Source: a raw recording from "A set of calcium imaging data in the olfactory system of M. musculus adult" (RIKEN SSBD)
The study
In vivo two-photon GCaMP imaging of sensory neurons, their axon terminals in olfactory bulb glomeruli, and mitral/tufted cells, comparing activity during nasal airflow and during odors at several dilutions.

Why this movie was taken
It is one trial of a concentration series with ethyl hexanoate and amyl acetate, here ethyl hexanoate 1:2700 (odor and dilution inferred from the file label). The mouse is tracheotomized, with artificial sniffing, one cycle per 0.6 s (inferred). GCaMP3 reports calcium in mitral/tufted cells, probably dendrites in glomeruli (inferred). Both panels show the same 509 x 24 µm strip, 0.66 µm per displayed pixel. Top: gray fluorescence, fixed contrast, lightly smoothed. Bottom: dF/F against the mean of 48-53 s, blurred by 4 µm: black no change, red +30%, yellow +80%, white +150% or more, blue -25%, cyan -50%. There are 207 frames, 0.106 s apart, each the mean of 3 scans, covering 48.0-69.8 s of a 73 s recording. Stimulus times are not recorded; odor onset at about 55 s is inferred from other trials and unconfirmed here. Detector offset was not subtracted, and motion and bleaching were not corrected. The trial was not chosen for what it shows and may be uneventful.

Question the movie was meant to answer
Does mitral/tufted calcium signal change during this odor trial at this dilution, and if so where, when and in which direction?

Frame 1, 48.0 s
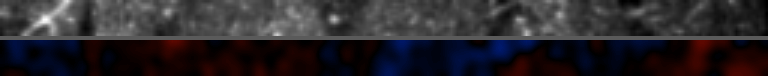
Mitral and tufted cells are the output neurons of the olfactory bulb. Each sends an apical dendrite into one glomerulus, where it branches into a tuft and receives glutamate from sensory axons that all express the same odorant receptor. Local interneurons inhibit both the axon terminals and the tufts, so an odor can raise calcium in some glomeruli and lower it in others. Because the mouse breathes through a tracheotomy, the pump alone draws air through the nose, about every 0.6 s, and from other work airflow itself can drive sensory neurons mechanically [PMC8007577]. The trial asks how ethyl hexanoate at 1:2700 changes this airflow-paced activity.

GCaMP3 fluorescence here comes from fine, grainy neuropil, probably interwoven dendritic tufts, plus a brighter branching process near one end that is likely a thicker dendrite. The dark gaps between may be blood vessels or unlabelled cells bordering glomeruli.

The circuit is most likely in its pre-odor state. Calcium sits close to its 48–53 s mean, with weak patches above and below, nearly all within about 10%, and no strongly active domain. These patches could be ongoing or sniff-linked activity, but a single frame cannot separate that from noise or slight tissue movement.

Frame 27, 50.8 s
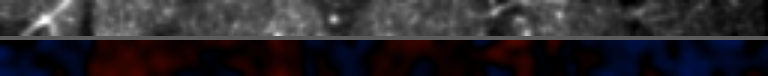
The mitral and tufted dendrites stay at their pre-odor baseline, but they are not silent: calcium rises and falls with each pump cycle. Around the thick dendrite it peaks near 48.2, 48.7, 49.3, 49.9 and 50.5 s, swinging about 7% to either side of its mean, and the neuropil on both sides of the isolated bright spot follows at about half that size. No domain holds a lasting rise or fall.

The tufts therefore probably receive a small volley of airflow-driven sensory input at every sniff. The domains do not peak quite together. At 49.0 and 50.8 s the dendrite's side has already turned low while the neuropil across the dark gap is still raised, as if the gap separated glomeruli with slightly different sniff phases.

Movement with each sniff could also modulate the signal, but it fits less well: the dendrite shifts sideways by only about 0.05 µm at the pump rate, and the bright spot, which a focus change should also dim, ripples by only about 1%.

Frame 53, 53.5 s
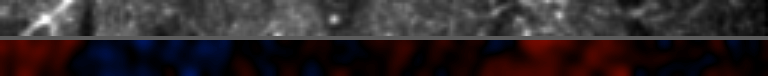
The tufts remain in their pre-odor state, with the pump rhythm running through the whole strip rather than settling at a new level. Calcium around the thick dendrite peaks near 51.1, 51.7, 52.3, 53.0 and 53.5 s, one peak per 0.6 s cycle, and falls about 7–10% below its mean between them. The high phase at 51.7 s and the low phase at 52.6 s are shared by most domains.

Airflow-driven sensory input arriving with every artificial sniff is the simplest explanation. Neighboring domains ride the rhythm unequally: the dendrite's side swings most, the neuropil flanking the isolated bright spot about half as much, and the spot itself hardly at all. At 53.5 s the dendrite's side is raised while neuropil just across the dark gap is still slightly low, and tissue beyond the curved process is raised by about 7%. Such differences suit glomeruli with different airflow sensitivity and phase better than one shared movement, though a single imaging plane cannot exclude small depth shifts.

Across the gap the average level also slips by a few percent over these seconds, so some of the lowering there predates any odor.

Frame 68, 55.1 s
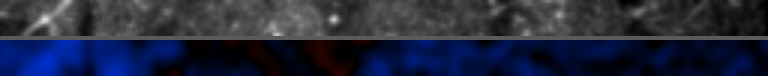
The tufts leave their pre-odor rhythm only at the very end of this interval. Until 54.7 s, calcium around the thick dendrite keeps peaking once per pump cycle, near 54.1 and 54.7 s. The neuropil just before the isolated bright spot briefly stands out at 54.7–54.8 s, averaging about 12% above baseline and 20% in places, while tissue beyond the spot stays slightly low. At roughly 80 µm this patch is about the size of a glomerulus, so tufts sharing one sensory input could have been active together, but it is back at baseline by 55.1 s.

By then most of the strip has dropped. The thick dendrite's side lies about 14% below its mean and the domain across the dark gap about 9% below; the dendrite's earlier troughs reached about 10%. In the other trials of this series the dendrite's side falls at this same moment, 55.0–55.4 s, and the two amyl acetate trials begin their strong excitation then. This is therefore probably the start of odor-evoked inhibition, or of reduced sensory drive, around the inferred odor onset. The pace suits GCaMP3, which half-decayed in about 0.2 s in cortical neurons [PMC3465963].

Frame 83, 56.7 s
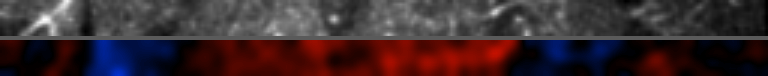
The tufts now respond with opposite signs in neighboring domains, the first pattern here to outlast the 0.6 s sniff cycle. The isolated bright spot is raised first, from 55.2 s, and holds about 10% with almost no ripple. Calcium near the curved process is raised by 55.4 s, and by 56.7 s the rise fills the neuropil between them, about 14% above baseline on average and up to 25% near the curved process, with about 9% before the spot. This region is longer than one typical glomerulus, whose median diameter in mice is about 78 µm [PMC12686850]. The gradual build-up suits sensory excitation accumulating over successive sniffs.

On both sides of the dark gap calcium falls to about 18–20% below baseline by 55.5–55.6 s. The dendrite's side climbs back to its mean by 56.7 s, although part of that is ripple phase, while the roughly 50 µm domain across the gap is still about 8% low. Beyond the curved process, calcium settles about 5% low. Local interneurons may suppress ongoing activity in these domains, or their sensory drive may fall. The opposite signs and separate recoveries argue against a shared shift in depth. The timing fits the inferred odor onset.

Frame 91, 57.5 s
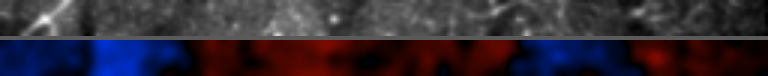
The tufts hold the opposed pattern through this interval: calcium stays raised from before the isolated bright spot to the curved process, and low across the dark gap from the thick dendrite. A second low domain, roughly 65 µm wide just beyond the curved process, stays about 6% below baseline. Glomeruli excited by their sensory axons, beside others held down by local interneurons, would give such a mosaic, though reduced sensory input could also lower the signal.

The pump rhythm rides on this. The center brightens to about 17% at 57.2 s and falls to about 5% by 57.5 s, while the domain across the gap goes from about 4% to 13% low. The dendrite's side swings from 7% above to 7% below its mean, no larger than its swings before the odor, so each sniff probably still drives it. Averaged over a cycle it is back at baseline, so it has recovered while the domain across the gap remains low.

The low domain beyond the curved process has almost lost the ripple it showed earlier. Suppression or withdrawal of its airflow drive would do this. The far end has become weakly raised, by about 5–7%.

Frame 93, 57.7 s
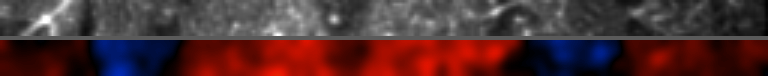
The tufts enter another high phase of the sniff rhythm without losing the opposed pattern. Between the two low domains, calcium climbs from roughly 5–7% above baseline to about 20% within 0.2 s, first most clearly between the isolated bright spot and the curved process, then on both sides of the spot. The spot itself hardly joins the upswing, a hint that two glomeruli may border there.

The previous high phase came near 57.2 s, so the spacing is about one pump cycle. A fresh volley of sniff-driven sensory input would lift the excited tufts at this pace. The thick dendrite's side also goes from low to slightly raised, as it did in clean air, and the domain across the dark gap becomes shallower, so the same sniff reaches those tufts too. Beyond the curved process calcium shifts by only about 2%.

The low domains keep their sign and place through this upswing, which suggests sustained suppression or reduced input beneath the rhythm. The far end rises only a little, so the swing is not uniform.

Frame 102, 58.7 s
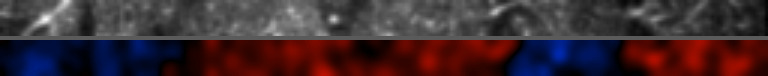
The tufts keep the opposed pattern for another second, and the far end now joins it. Neuropil beyond the second low domain stays raised throughout and averages about 15% above baseline by 58.6 s, about 20% in places, so the far end is a probable third excited region, perhaps another glomerulus with sensory input from this odor.

The sniff rhythm continues: the thick dendrite's side and the center fall by 58.1–58.2 s, peak at 58.4–58.5 s and fall again by 58.7 s, one pump cycle. The weaker center at the end is therefore mostly rhythm phase, not a fading response. The far end peaks near 57.9 and 58.6 s, about 0.1 s after the center, whereas before the odor its small ripple led the center by about 0.1 s. An odor that shifts when these tufts fire within the sniff would do this; a shared movement would not change the order.

The two low domains now differ. The one beyond the curved process stays about 5–7% low, while the one across the dark gap, about 15% low two seconds earlier, averages only about 4% below baseline, so its suppression appears to be weakening.

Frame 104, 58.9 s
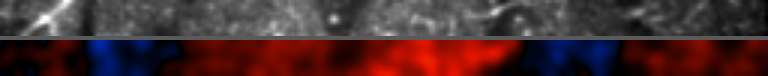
The tufts enter another upswing, and this time one domain pulls ahead. Between the isolated bright spot and the curved process, calcium nearly doubles its elevation within about 0.1 s, from 13% to 23% on average and past 30% in places by 58.9 s, while neuropil before the spot rises only modestly and tissue around the spot stays weak. At roughly 100 µm and sharply bounded by the curved process, the leading domain fits one large glomerulus whose tufts share strong sensory input, which strengthens the hint of two glomeruli bordering at the spot.

The previous peak was near 58.4 s, so the timing again matches the pump, and a new sniff-driven volley probably causes it. The thick dendrite's side also flips from slightly low to slightly raised, as it does on most sniffs. The far end weakens slightly instead, which fits its peaking later in the cycle than the center.

Across the dark gap, calcium averages about 5% below baseline, so the low domain there persists but is much shallower than at odor onset. The one beyond the curved process becomes slightly shallower but keeps its sign.

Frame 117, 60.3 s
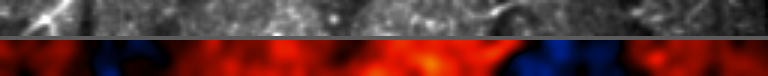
The tufts keep the mosaic of raised and lowered calcium, and the excited center reaches its highest level yet: it averages about 30% above baseline at 60.2–60.3 s, and a small patch between the isolated bright spot and the curved process reaches about 50%. The same patch stands out at 59.1 s, so it may be a cluster of strongly driven dendrites.

The sniff rhythm continues, with center peaks near 59.0, 59.6 and 60.2 s. The domain before the spot lags by about 0.2 s in the first of these cycles, peaking near 59.2 s, but peaks together with the center in the next two. So the domain that pulled ahead at 58.9 s was partly just earlier, and this timing difference is not fixed. The far end is more consistent: it peaks about 0.1 s after the center in all three cycles, as tufts receiving sniff-driven input at a different phase would.

Beyond the curved process, calcium stays about 6% low with almost no ripple, consistent with steady suppression or lost airflow drive. Across the dark gap, it reaches baseline at 59.6 and 60.3 s but is about 8% low between, so suppression there is weaker. The far end remains raised by about 10–15%.

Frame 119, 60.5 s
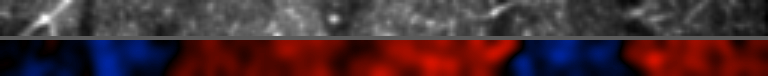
The tufts go into the falling phase of the sniff rhythm, with the mosaic intact beneath it. Between the isolated bright spot and the curved process, calcium drops from about 30% to 17% above baseline in 0.2 s, and the hot patch loses most of its lead, from about 50% to 28%. A loss this size could be GCaMP3 decaying between sniff-driven volleys; its half-decay was about 0.2 s in cortical neurons [PMC3465963].

The other end falls at the same pace. The thick dendrite's side goes from about 10% above to slightly below its mean, and the domain across the dark gap sinks from baseline to about 7% low, swings no larger than those in clean air before the odor. The far end scarcely changes, in keeping with its later peak, so the tissue is not brightening and dimming as one sheet.

The domain before the spot falls together with its neighbor this time, so the lag seen near 59.2 s is absent in this cycle. Beyond the curved process calcium stays about 5–7% low, and this remains the steadier decrease; the domain across the gap still follows the rhythm.

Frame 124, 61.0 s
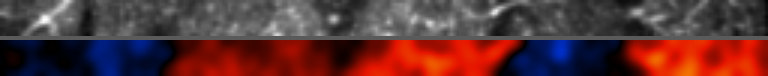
The excited tufts now fire in sequence within one sniff cycle, and the far end begins an unusually strong response. Between the isolated bright spot and the curved process, calcium rises from about 20% to 30% above baseline at 60.7 s, peaks near 35% on average and 54% in its hot patch at 60.9 s, and has begun to fall by 61.0 s. The far end is weakest at 60.6–60.7 s, about 11%, then climbs to 32% on average and about 50% in places at 61.0 s, roughly double its earlier sniff peaks.

The late start fits the far end's usual phase after the center, but the size does not: something beyond another sniff volley has been added. Uniform movement would not explain it, because the thick dendrite's side stays near or slightly below baseline as the far end surges. This comes about 6 s after the response began, so a change in the odor stream is possible.

The domain before the spot stays near 10% until 60.9 s, then rises to 16% as its neighbor falls. Both low domains stay low throughout, the one beyond the curved process between two strongly excited neighbors, as local suppression or reduced input would predict.

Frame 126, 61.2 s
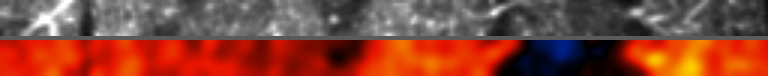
The tufts around the thick dendrite switch from low to strongly raised calcium, the largest swing at this end so far. Both the dendrite's side and the domain across the dark gap climb from about 2–6% below baseline to 30–34% above within 0.2 s, well past any earlier sniff peak. The other four trials of this series, with either odor, also rise at these two sites at 61.1–61.6 s, more weakly with amyl acetate, and in the amyl acetate trials the strong central excitation collapses soon afterward. So this is probably a burst triggered by odor offset, on the first odor-free sniffs. From other work, tufts suppressed during an odor can rebound after it ends [PMC13066794]. A focus shift fits poorly, since the isolated bright spot stays at about 10%.

The far end has already reached about 45% by 61.1 s, with patches near 70% at 61.2 s, so it leads the dendrite's side by about 0.1 s. The center rises again, to about 39%.

Beyond the curved process, calcium stays slightly below baseline, though less so, even as its neighbors rise.

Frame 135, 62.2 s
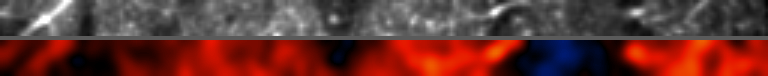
The tufts around the thick dendrite finish a brief burst of activity rather than settling into a new excited state. Calcium on both sides of the dark gap peaks near 43% above baseline at 61.3–61.4 s, shows a smaller peak or shoulder one pump cycle later at about 61.9 s, and falls to about 10% by 62.2 s. It takes about 0.4–0.7 s to halve, slow enough for GCaMP3 to follow, so waning discharge over two sniffs is the likely course. The other trials of this series burst at this site too, with a similar brevity, as a response to odor offset would.

At 61.5 s the domain across the gap is near 40% while the neuropil leading to the spot is only about 17% above baseline. That neighbor rises at 61.8–61.9 s, to about 34%, as the first domain fades. Such opposite timing across a sharp border supports two glomeruli, and uniform movement would not produce it.

The center stays at about 26–40%. The far end holds about 45% until 61.7 s, then subsides to about 27%. Beyond the curved process, calcium rises slightly above baseline at 61.3–61.4 s, then sinks back to about 4% below.

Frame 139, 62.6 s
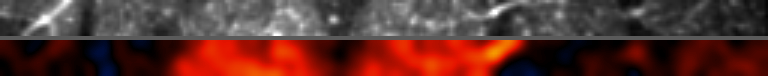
The excited tufts part company here: calcium climbs before the isolated bright spot while it collapses at the far end. The domain before the spot goes from about 20% to 30% above baseline by 62.5–62.6 s, about 0.7 s after its rise at 61.8–61.9 s, as a new sniff-driven volley would produce. It again stops sharply at the border with the domain across the dark gap, which stays near baseline, strengthening the case for two glomeruli there. The center dips to about 20%, then recovers to 28%, strongest along the curved process. Since odor delivery has probably ended, excitation on both sides of the spot seems to outlast it, perhaps because odor lingers in the nose or the circuit stays active.

The far end falls steadily from about 27% to 8%. GCaMP3 decay after waning input could explain this; a bright structure and a fine process there fade with the surrounding neuropil.

Beyond the curved process, calcium rises from about 4% below baseline to 4% above at 62.4 s and stays close to baseline. Suppression may be easing, but it also neared baseline at 61.3 s while its far neighbor was strong, so a link with that neighbor is only a guess.

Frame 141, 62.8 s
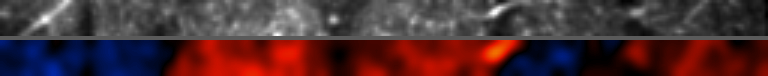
The tufts enter a falling phase, and the opposed pattern returns. Calcium on both sides of the spot drops from about 28–30% to 17–21% above baseline within 0.2 s, a loss that GCaMP3 decay between sniff-driven volleys could produce. Over the same 0.2 s, tissue on both sides of the dark gap sinks from about 3% above to 5–7% below baseline. A drop of this size matches the usual trough between sniffs, so it needs no separate cause.

Beyond the curved process, calcium slips back to about 3% below baseline, so the easing of the decrease there was brief. The far end does not join the fall and recovers slightly, to about 11%, which argues against a uniform shift.

A narrow strip along the curved process stays near 50% while the tufts beside it fade. This process could be an active dendrite that keeps its calcium longer than the surrounding tufts. It borders a low domain, so a sideways shift could exaggerate the contrast, but nearby tissue stays within about half a micrometer of its earlier position.

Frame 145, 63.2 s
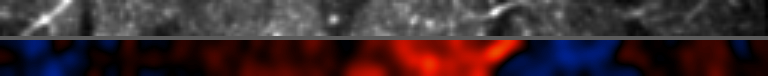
The excited tufts on either side of the isolated bright spot now part ways. Before the spot, calcium falls from about 21% to 6% above baseline over 0.4 s, a pace that suits GCaMP3 decaying after input wanes. After the spot, it dips to about 13%, then rebuilds from 63.1 s to about 20% on average and 30% in places, probably on a new sniff-driven volley. Opposite changes across this border again support two glomeruli and argue against uniform movement.

The domain before the spot was high at 62.5–62.6 s, so a strict one-cycle rhythm would have raised it again now. These tufts seem to skip this cycle, as would happen when each volley becomes too weak to drive them.

Beyond the curved process, the low domain widens and deepens to about 7% below baseline even as the center climbs. Tissue around the dark gap returns close to baseline, only patchily low, while the far end weakens to about 3%.

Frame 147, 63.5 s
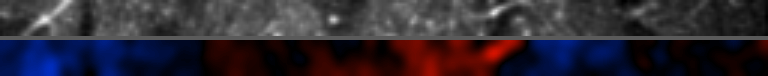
The tufts go through another falling phase, and the excited response now looks weaker. In the center, calcium drops from about 20% to 9% above baseline within 0.2 s. Before the isolated bright spot, it slips to about 3%, well below the 21% of the 62.8 s trough, and the far end reaches baseline for the first time since it joined the response. Lower levels at a similar phase suggest waning sensory input, as expected when odor clears after offset, or adaptation, but one cycle cannot establish it.

On both sides of the dark gap, calcium sinks to about 6–10% below baseline, a fall the size of its ordinary sniff trough. The neuropil leading to the spot stays slightly raised beside it, which preserves the glomerular reading.

Beyond the curved process, calcium stays about 6–7% low and barely follows the downswing. Its failure to follow the sniff rhythm that its neighbors still show suggests that airflow-driven activity there remains suppressed, or that its sensory input is reduced.

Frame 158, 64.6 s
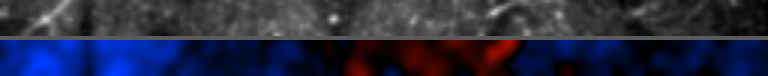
The excited response is now shrinking toward the center, which supports the waning suggested at 63.5 s. Before the isolated bright spot, calcium reaches baseline by 63.9 s and stays at or slightly below it, even when the center rebounds to about 16% at 64.4 s. The far end also settles about 3–5% below its pre-odor mean. These tufts probably no longer receive effective sniff-driven odor input. Bleaching contributes little, since the isolated bright spot stays at or just above its starting level.

The center still cycles: it sinks to about 5% near 64.1 s, recovers within 0.3 s, then weakens again by 64.6 s, at pump pace. Odor left in the nose after offset could sustain it.

Across the dark gap, calcium stays about 10% low through the 64.4 s upswing and reaches about 16% below baseline at 64.6 s, and the thick dendrite's side falls with it to about 18% below. Their cycle averages have slipped steadily since 63 s, so the sniff trough rides on a slower decline, perhaps renewed inhibition or reduced airflow drive after the burst. Beyond the curved process, the low domain stays about 5% low, now hardly distinct from the far end.

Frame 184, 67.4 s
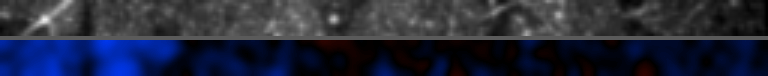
The excited tufts have now switched off, leaving the thick dendrite's end low. In the center, calcium is nearly back to baseline by 65.0 s, reaches about 8% below it at 66.4 s and by 67.4 s sits close to baseline. The curved process holds a weak rise until about 66.0 s. The small pump-paced ripple of clean air persists, so the tufts still follow airflow without odor drive. Because the burst near 61.2 s probably marked odor offset, central excitation outlasted it by almost 4 s; in the other ethyl hexanoate trials it also persists, longest at 1:100, as slow clearance of odor would predict.

Beyond the curved process, tissue returns close to baseline at 64.9 s, as the excitation beside it ends. Lateral inhibition would predict this, but so would returning sensory input: elsewhere, lowered mitral/tufted calcium nearly always accompanied lowered glutamate input [PMC8059884].

Across the dark gap, calcium stays about 10–17% low within its usual border, and the thick dendrite's side averages about 13% low while still swinging with each sniff. Lasting inhibition or reduced airflow drive is possible. Bleaching is unlikely, because the isolated bright spot remains at its starting level, though slow local depth drift could contribute.

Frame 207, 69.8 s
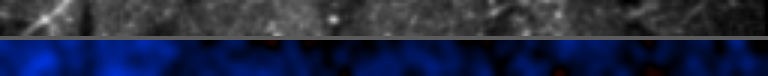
The tufts stay switched off through the end of the movie, with no new excitation. From 68.2 s the center, between the isolated bright spot and the curved process, swings with the pump between about 4% and 10% below its pre-odor mean, and by 69.8 s most of the strip is slightly low. Withdrawn sensory drive or after-inhibition could leave ongoing activity reduced, and slow depth drift would look similar. General bleaching is less likely, because the isolated bright spot stays within about 3% of its starting level and the far end only about 3% low.

Across the dark gap, calcium stays about 8–17% low, but by 69.2–69.8 s it contrasts less with its neighbors. The other ethyl hexanoate trials show at most a 5% lowering there at this time, so much of it may be drift of this trial's baseline. The thick dendrite's side still swings with each sniff, from about 5% below at 68.4–68.5 s to 18% below at 69.4 s; a similar late lowering there recurs in the other trials.

Over the trial, the clearest probable odor effect remains sustained excitation in the center from about 56 s until about 65 s, beside briefer excitation, local suppression and a burst near 61.2 s.

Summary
Mitral and tufted cells extend tufts into glomeruli, where sensory axons excite them and local interneurons can suppress them, so one odor can raise calcium in some domains and lower it in others. Before 55 s, GCaMP3 already rippled with the 0.6 s pump cycle, by about 7% around the thick dendrite and 4% in the center, probably airflow-driven input. From 55.1 s both sides of the dark gap fell to about 20% below baseline, then partly recovered. The isolated bright spot rose at 55.2 s; the center filled by 56.7 s and built to about 35% at 60.9 s. The far end joined by about 57.5 s, and the domain beyond the curved process stayed about 6% low. At 61.0–61.4 s the far end and both sides of the dark gap burst to about 45% and soon faded. This recurs in the other trials, about 6 s after their onset, so it probably marks odor offset. Central excitation outlasted it until about 65 s.

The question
Yes, calcium changes in both directions. It rises on both sides of the bright spot and at the far end, and falls beyond the curved process and, at onset, around the dark gap. Frames at 57.5, 60.5 and 62.8 s show this mosaic; 48.0 s shows only weak patches, and 69.8 s shows no excitation. The sustained central rise, from about 56 to 65 s, is the firmest result. The other ethyl hexanoate trials repeat the mosaic, with average central rises during odor of about 4% at 1:100, 13% at 1:900 and 17% here. Amyl acetate instead drives the center and the domain beyond the curved process by 80–110%, so the pattern is odor-specific. Unrecorded stimulus timing, one trial per dilution and no blank-air trial leave the cause probable. Uncorrected depth drift still clouds the late lowering near the dark gap.

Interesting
1. The far end's ripple led the center by about 0.1 s in clean air but lagged it by about 0.1 s during odor, here and at 1:900. Odor may therefore shift the sniff phase at which these tufts fire. Confidence is moderate. Faster imaging with recorded pump phase, and blank trials, could test it.

2. The domain beyond the curved process nearly lost its sniff ripple (2.1% to 0.5%) while its calcium was lowered, in all three ethyl hexanoate trials. Movement would not remove the ripple so selectively. Lateral inhibition could, but elsewhere lowered mitral/tufted calcium nearly always came with reduced glutamate input [PMC8059884]. Confidence is moderate for the decrease, low for its cause. Imaging glutamate or sensory terminals alongside the tufts, with and without local GABA receptor blockers, could separate these.

3. Tissue on both sides of the dark gap, lowered at odor onset, burst at 61.1–61.6 s in every trial of the series, most weakly with amyl acetate. This looks like an offset rebound, as described in awake mice [PMC13066794], or a new volley on the first odor-free sniff. Confidence is moderate to high that it is real, low for its mechanism. Varying odor duration, with recorded valve timing, should move the burst.

